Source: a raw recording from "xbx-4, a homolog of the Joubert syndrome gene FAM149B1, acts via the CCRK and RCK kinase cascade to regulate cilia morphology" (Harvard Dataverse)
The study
The authors film GFP-tagged XBX-4 in sensory cilia of live worms, wild type or mutant for dyf-18 (the worm CCRK kinase), in amphid and AWA neurons of the head and phasmid neurons of the tail. Kymographs and particle velocities were derived from some recordings.

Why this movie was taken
It is one of several wild-type phasmid recordings, collected for comparison with dyf-18. All recordings were deposited, including those filed as not moving or discarded; which group this one belongs to is not stated. Grey is XBX-4::GFP, expressed from the xbx-4 promoter (promoter and tag order inferred from the file name). Dendrites and tissue autofluorescence may also appear; no structures are labelled. Single plane, one channel (488 nm), 512 x 512 px, 0.133 µm per pixel (field about 68 µm); 308 frames about 0.301 s apart, 0 to 92.3 s. No stimulus is recorded; age, immobilisation and body orientation are unknown. Lightly smoothed, fixed contrast (gamma 0.79), brightest spots may clip, no bleach correction. The stack was probably motion-aligned, so shifting black edges and whole-image jumps or rotations can be artefacts.

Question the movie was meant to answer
Where is XBX-4::GFP in wild-type phasmid cilia, and does any of the signal move along them during the recording?

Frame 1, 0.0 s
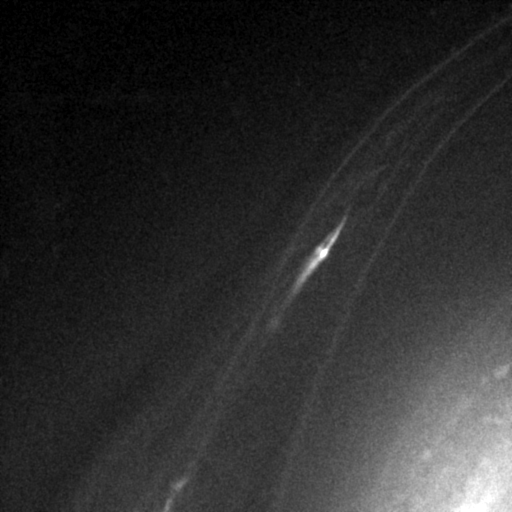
The phasmids are paired chemosensory organs in the worm's tail. On each side, the PHA and PHB neurons send dendrites toward the tail tip, and each dendrite ends in a microtubule-based cilium, about 8 µm long (PMC11043347), reaching through a channel made by sheath and socket glia. From other work, kinesin-2 motors carry IFT trains from the ciliary base to the tip, and dynein brings them back, at roughly 0.5 to 1.2 µm/s. Human FAM149B1 has been linked to kinases that control ciliary length and IFT, so the question is whether wild-type XBX-4 sits still in the cilium or travels along it.

At the start, XBX-4::GFP is concentrated in one slender bundle about 12 to 13 µm long. Its strongest focus lies mid-bundle with a weaker one about 1 µm beside it. From these two, strands run side by side and merge into a point about 6 µm away, as PHA and PHB cilia do where their distal segments overlap (PMC5331336). The tail outline narrows in that direction too, so the taper is probably the cilia, the foci their bases, and the broader, fading segment on the other side the dendrite endings. No base marker confirms this. A weak spot and a labelled process at the field edge lie farther along the dendrite side, probably on dendrites. The broad glow beyond the tail outline is probably gut autofluorescence; the long thin lines probably belong to cuticle or body wall. One frame cannot show movement.

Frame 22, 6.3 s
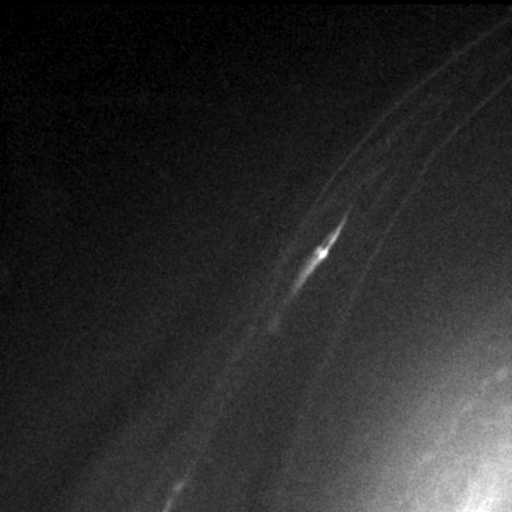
The phasmid endings hold a stable XBX-4::GFP distribution over these six seconds. The main focus stays in place and keeps its dominance, the tapering strands keep their length, and the broader segment on the other side and the faint spot beyond it also persist. The focus therefore looks like an anchored or retained pool, not a particle in transit. The weaker focus beside it has about half the signal, as could happen if PHA and PHB each concentrate XBX-4 at a ciliary base but differ in amount or depth; the pairing is a guess.

The tail itself is not quite still. At 3.3 s a twitch lasting well under a second shifts the tissue: the process at the field edge brightens by about half while the broader segment dims by a fifth, and both then recover. So brief a change across tens of micrometres is tissue crossing the focal plane, not transport.

At the IFT speeds given earlier, a train would travel about 3 to 7.5 µm in this time, half or more of the tapering segment. No XBX-4 particle can be followed doing so, and six seconds are too few to show a directional trend against the bright steady pool. A constant profile fits either immobile protein or balanced two-way traffic.

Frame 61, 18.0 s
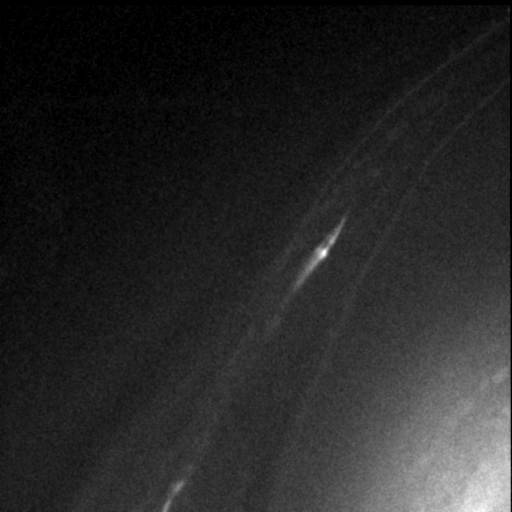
The tail twitches repeatedly while the phasmid endings keep XBX-4::GFP in the same arrangement. At least six brief jerks, about 1.2 to 2.4 s apart, each shift the tissue for a fraction of a second: the process at the field edge brightens by about half, the broader segment and the faint spot usually dim by up to a quarter, and all recover at once. These are probably small body-wall contractions tilting the tail through the focal plane. The view at 18.0 s catches the onset of another, so its clearer edge process, dimmer focus and softened spot are momentary.

Between twitches the main focus stays put, with its weaker neighbour beside it. A slow train at 0.5 µm/s could have crossed nearly the whole taper in this time, so the persistent focus is better explained by a retained pool, or one replaced as fast as it leaves, than by a slow-moving cargo packet.

The signal also sinks slowly in the taper, while the presumed gut glow falls smoothly, as bleaching would produce. The taper looks faintly beaded, but no bead can be followed and its fluctuations show no clear direction in this interval, so transport remains open.

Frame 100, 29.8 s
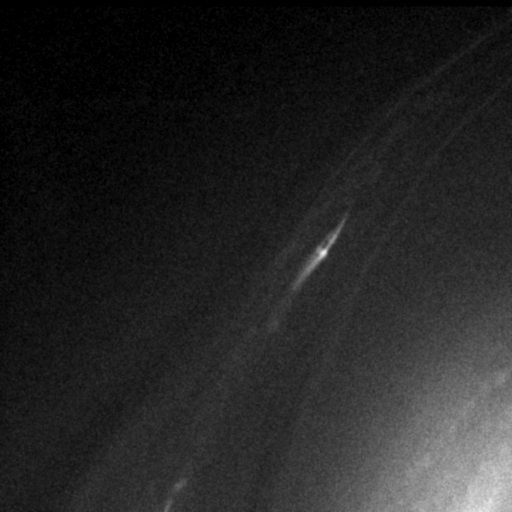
XBX-4 shows its first sign of movement in the phasmid cilia, although the overall pattern is unchanged. Small brightness fluctuations in the taper tend to reappear farther from the focus a moment later, at about 0.9 to 1.0 µm/s, while the broader segment shows no comparable pattern. That direction and speed fit XBX-4 riding anterograde IFT trains from base to tip. The evidence is a trend over the whole interval: single trains are too dim against the steady pool to follow with confidence.

The main focus remains mid-bundle, its weaker neighbour lies beside it, and both segments keep their extents, so most of the visible protein is retained or replaced as fast as it leaves. The two strands of the taper separate clearly near the focus and merge toward the tip, strengthening the idea of neighbouring cilia, though their assignment to PHA and PHB is still a guess.

The tail goes on twitching, about every 1.5 s. The process at the field edge flashes brighter with each jerk and the broader segment usually dims, then both recover. The compact spot and dimmer edge process at 29.8 s are a return to the resting position, not redistribution of XBX-4. Focus and gut glow also decline slowly, probably through bleaching with some focus drift.

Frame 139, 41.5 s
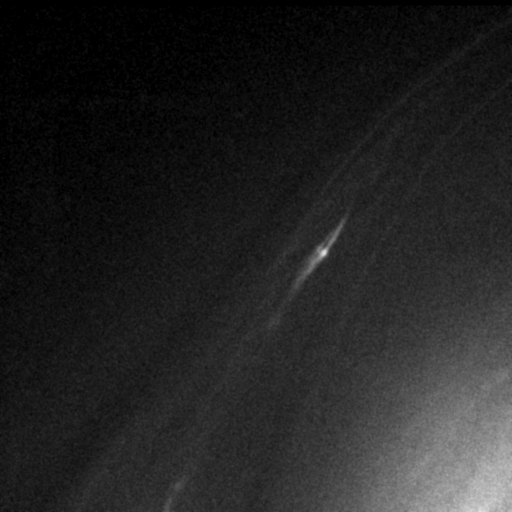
The phasmid endings keep their XBX-4::GFP pool in place past 40 s while the taper again shows outward drift. Fluctuations in the taper recur farther from the focus at close to 1 µm/s, with no matching pattern in the broader segment, as expected if kinesin-2 trains carry some XBX-4 along the cilia. Individual trains still cannot be followed, and return traffic is not clearly resolved. With the profile unchanged, XBX-4 leaving the focus must be matched by arrivals or be a small part of an anchored pool.

The main focus and its weaker neighbour remain side by side, and the two strands leaving them still converge toward the tip, so the paired-cilia reading holds. A faint strand joins the broader segment to the weak spot about 12 µm from the focus, and it keeps the same strength relative to that segment. Such a long, dim process suits a dendrite on that side.

The tail movement changes character. Twitches at 30.4 and 31.9 s are followed by a stronger one at 36.7 s, when the focus loses about a quarter of its signal as the edge process brightens, and then the tail lies quiet. The presumed gut glow declines smoothly throughout, as expected from bleaching.

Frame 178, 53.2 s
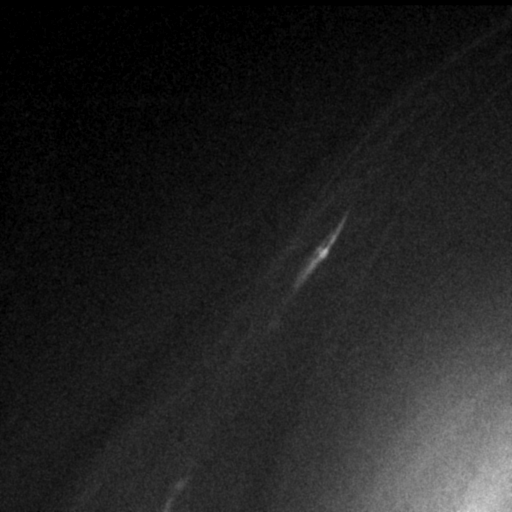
With the tail now quiet, outward movement along the phasmid cilia stands out more clearly against the fixed XBX-4::GFP pool. Several faint streaks run from the middle of the taper toward its tip, mostly at about 0.9 to 1.1 µm/s, and the drift averaged over the interval has the same direction and speed. This fits anterograde IFT carrying a minority of XBX-4. No streak is strong enough alone to be called a single train, and the broader segment shows no comparable drift, which supports its reading as dendrite.

The main focus stays mid-bundle, the taper still reaches about 6 µm from it and the broader segment is unchanged in extent. A retained or steadily replenished pool remains the best reading for most of the protein.

The focus and taper end dimmer, while the broader segment changes little. Partial defocus with bleaching probably explains this: the focus has not spread or moved, neither segment brightens as if receiving its XBX-4, and the presumed gut glow keeps falling smoothly. The process at the field edge persists with a small local spot that stays in place.

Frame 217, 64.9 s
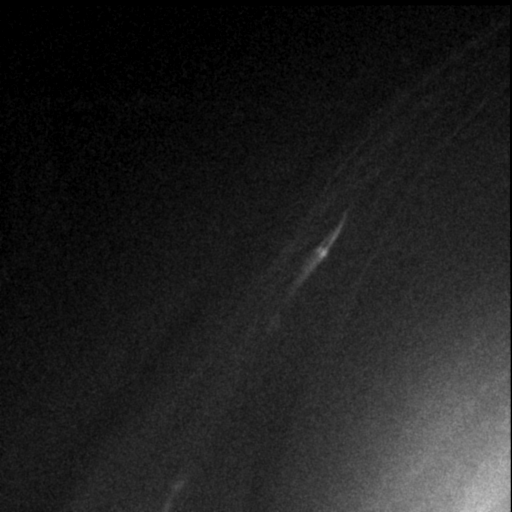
The phasmid endings keep the same XBX-4::GFP pool, but the tissue moves through the focal plane for about three seconds. From about 56 to 59 s the main focus brightens by more than half, and the broader segment, the weak spot 12 µm away and the process at the field edge nearly double, while the far end of the taper fades to about half or less. By 60 s this has reversed.

XBX-4 carried at IFT speeds could not reach structures up to about 37 µm apart within a second or two, so a sustained tilt or focus shift, perhaps from a body movement, is far likelier than transfer from taper to broader segment. It lasts several times longer than the earlier twitches. Focus and broader segment return almost to their starting levels, so much of their earlier dimming was defocus; bleaching still contributes, since the presumed gut glow barely rebounds. The weaker neighbour gains only about a fifth, as if it lies at a different depth.

By 64.9 s the focus and broader segment are dimmer than before the tilt, and the taper keeps its length. After the tilt, fluctuations in the taper again drift outward at about 0.9 to 1.0 µm/s, consistent with anterograde IFT, though no single particle can be followed. The focus itself has not travelled, which still favours a retained or balanced pool.

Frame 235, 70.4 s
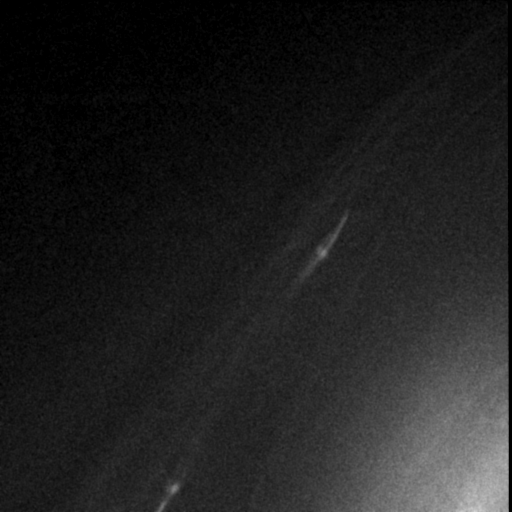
The tail jerks sharply at the end of this interval, and the phasmid endings are carried out of focus. At 70.1 s the whole bundle blurs and the main focus drops to about 40% of its signal. By 70.4 s it has partly recovered, while the broader segment is still dim, the weak spot 12 µm away is nearly lost and the process at the field edge has sharpened into a compact spot with a thin strand leaving the field.

Opposite changes about 37 µm apart within less than a second would need transport at 40 µm/s or more, far beyond IFT. The tail has probably tilted or shifted, and the coincident alignment jump supports this. It resembles the earlier twitches, with the edge process brightening as the broader segment dims, but is stronger. The spot and strand show that XBX-4 is locally concentrated in the edge process; its position on the dendrite side suits a swelling along a labelled dendrite, though another ending cannot be excluded.

Before the jerk, the focus stays fixed and the taper about 6 µm long, so most XBX-4 still behaves as a retained or balanced pool. Fluctuations in the taper continue to drift outward at about 0.9 to 1.0 µm/s, as anterograde IFT would, without any single particle that can be followed.

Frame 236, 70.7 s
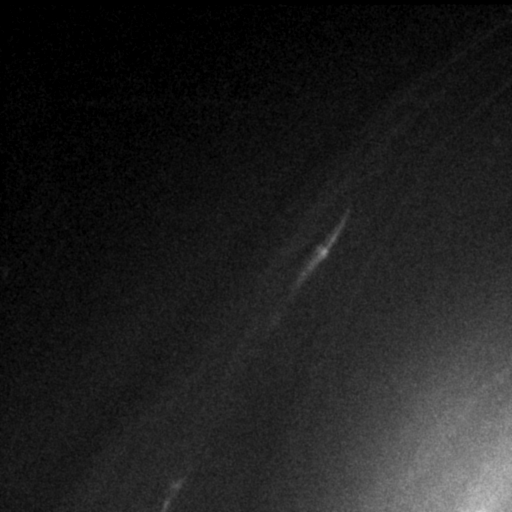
The phasmid endings return almost at once toward their earlier XBX-4::GFP appearance, so the change at 70.4 s was a brief tilt or twitch of the tail and not a redistribution of protein. Within 0.3 s the main focus and the broader segment brighten again and the weak spot beyond it reappears, while the process at the field edge dims by about a third but keeps its spot and strand. The body-wall lines sharpen at the same time, as expected if the whole tissue is moving back through the focal plane.

IFT would carry XBX-4 only about 0.15 to 0.36 µm in this time, far too little to refill that segment. The main focus, its weaker neighbour and the taper keep their arrangement, so the retained or balanced pool still holds. A step this short would be masked by the tissue shift and realignment, so the interval neither supports nor weakens the outward drift seen earlier in the taper.

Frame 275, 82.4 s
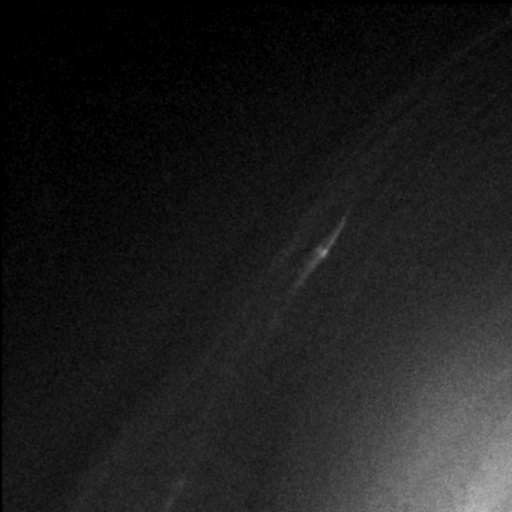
The phasmid endings settle after the tail movement and keep their XBX-4::GFP pool where it was. By 71.0 s, about 0.3 s later, the process at the field edge is back to its resting level and the focus and broader segment have recovered. The main focus stays mid-bundle beside its weaker neighbour, and the taper still extends about 6 µm. Returning to this layout after a tissue shift suggests that XBX-4 is held by the ciliary structure itself, through anchoring or balanced exchange.

The taper again shows outward drift at about 0.9 to 1.0 µm/s, weaker than before but still absent from the broader segment. This agrees with anterograde IFT carrying part of the XBX-4, so the stable profile probably hides some traffic and is not wholly immobile protein. Movement back toward the focus is not clearly resolved, and no particle can be followed along the whole cilium.

The focus slips to about three quarters of its level just after the jerk, the broader segment finishes slightly dimmer, and the presumed gut glow weakens too. Loss from several tissues without a gain elsewhere fits bleaching plus slight defocus, not XBX-4 export.

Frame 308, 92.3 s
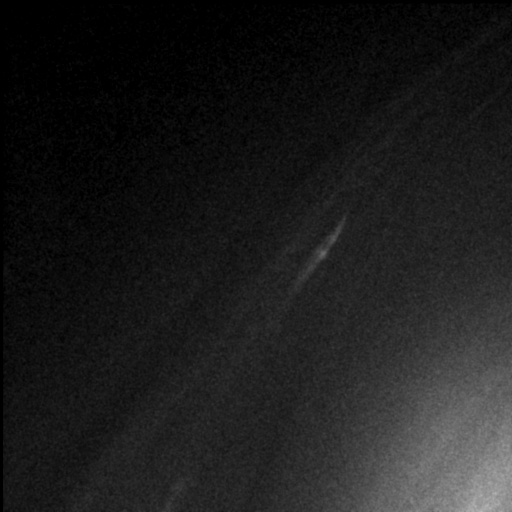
The phasmid endings finish the recording with XBX-4::GFP in the same place. The main focus fades gradually, losing about a third of its signal by 89 s and then holding steady, but it still ends about twice as bright as the adjoining taper. Its weaker neighbour fades in proportion and becomes hard to see in single views. The taper still reaches about 6 µm and the broader segment keeps its extent, with neither clearly gaining signal. Cumulative bleaching with slight defocus therefore explains the fading better than XBX-4 leaving the focus, although a small loss of protein cannot be excluded.

Over 92 s, XBX-4 stays enriched at one fixed site and along the processes on either side. If the focus is a ciliary base, as its position suggests, XBX-4 occupies the base, the cilium and the dendrite ending. The taper still shows a net outward drift at about 0.9 to 1.0 µm/s in these last ten seconds. That fits a small anterograde IFT-borne fraction moving through a larger pool that is anchored or exchanged in balance. Single trains and return traffic remain unresolved; sparser or brighter labelling would test them, and photobleaching recovery would test exchange.

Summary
The phasmid neurons PHA and PHB sense chemicals through cilia that, in other work, are built and maintained by kinesin-2 and dynein-driven IFT. Here XBX-4::GFP, reporting a protein linked through its human homolog to ciliary kinases, keeps one arrangement for 92 s. It concentrates at a fixed focus with a neighbour about half as bright, fills a taper of about 6 µm, and extends into a broader segment on the other side. Two strands leave the foci and merge toward the taper's tip, and the tail narrows the same way. Other wild-type recordings share this layout, so the taper is probably the paired cilia, the foci their bases and the broader segment the dendrite endings.

Within this fixed layout, fluctuations in the taper drift outward from the focus at about 0.9 to 1.0 µm/s, most clearly from 18 s onward. The broader segment shows no comparable drift. This fits a small fraction of XBX-4 on anterograde IFT trains within a larger anchored or exchanging pool.

The tail also moved. Brief twitches, typically 1.5 to 2 s apart, ran from 3 to 37 s; a tilt lasted from about 56 to 59 s, and a sharp jerk came at 70.1 to 70.4 s. Each changed brightness through focus and reversed. Bleaching plus defocus explains the overall decline; at 92.3 s the focus is still about twice as bright as the adjoining taper.

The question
The movie answers most of it. XBX-4::GFP localises to a fixed focus, the tapering strands and the broader segment, all visible at 0.0, 29.8 and 53.2 s and still recognisable at 70.7 and 92.3 s. If the taper is the cilia and the focus their bases, as the anatomy suggests, XBX-4 occupies both and the dendrite endings; no marker confirms this.

Some of the signal does move. Using every 0.3 s frame, the taper shows a net base-to-tip drift at IFT speed, and another wild-type recording, Phasmid-wt_225, shows similar drift with visible streaks. Here the evidence is statistical: no single particle could be followed with confidence along the cilium, the first 18 s show no clear trend, and return movement is not established. Most of the pool did not visibly travel.

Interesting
1. Outward drift was detected but return traffic was not. XBX-4 may ride anterograde trains and come back by diffusion or in smaller, dimmer groups, or returning trains may simply be hidden by the steady signal. Confidence in outward movement is moderate to high; in a real asymmetry it is low. Two-colour imaging with an IFT protein, or photobleaching the cilium before recording, would test it.

2. The weak spot about 12 µm away and the edge process about 37 µm away lie roughly in line with the broader segment, on the side away from the tail tip. They are probably swellings or in-focus stretches of dendrite supplying XBX-4 to the cilia; other wild-type tails show labelled dendrite on that side. Confidence is moderate. A phasmid membrane marker or dye filling, with a z-stack, would trace the connection.

3. The main focus is brighter than its neighbour, roughly 1 µm away. During the tilt at 56 to 59 s the main focus gained more than half and the neighbour only about a fifth, so they probably lie at different depths. PHA and PHB could still hold different amounts of XBX-4, but confidence in that is low. Cell-specific markers, a transition-zone marker and XBX-4 at endogenous levels would test it.

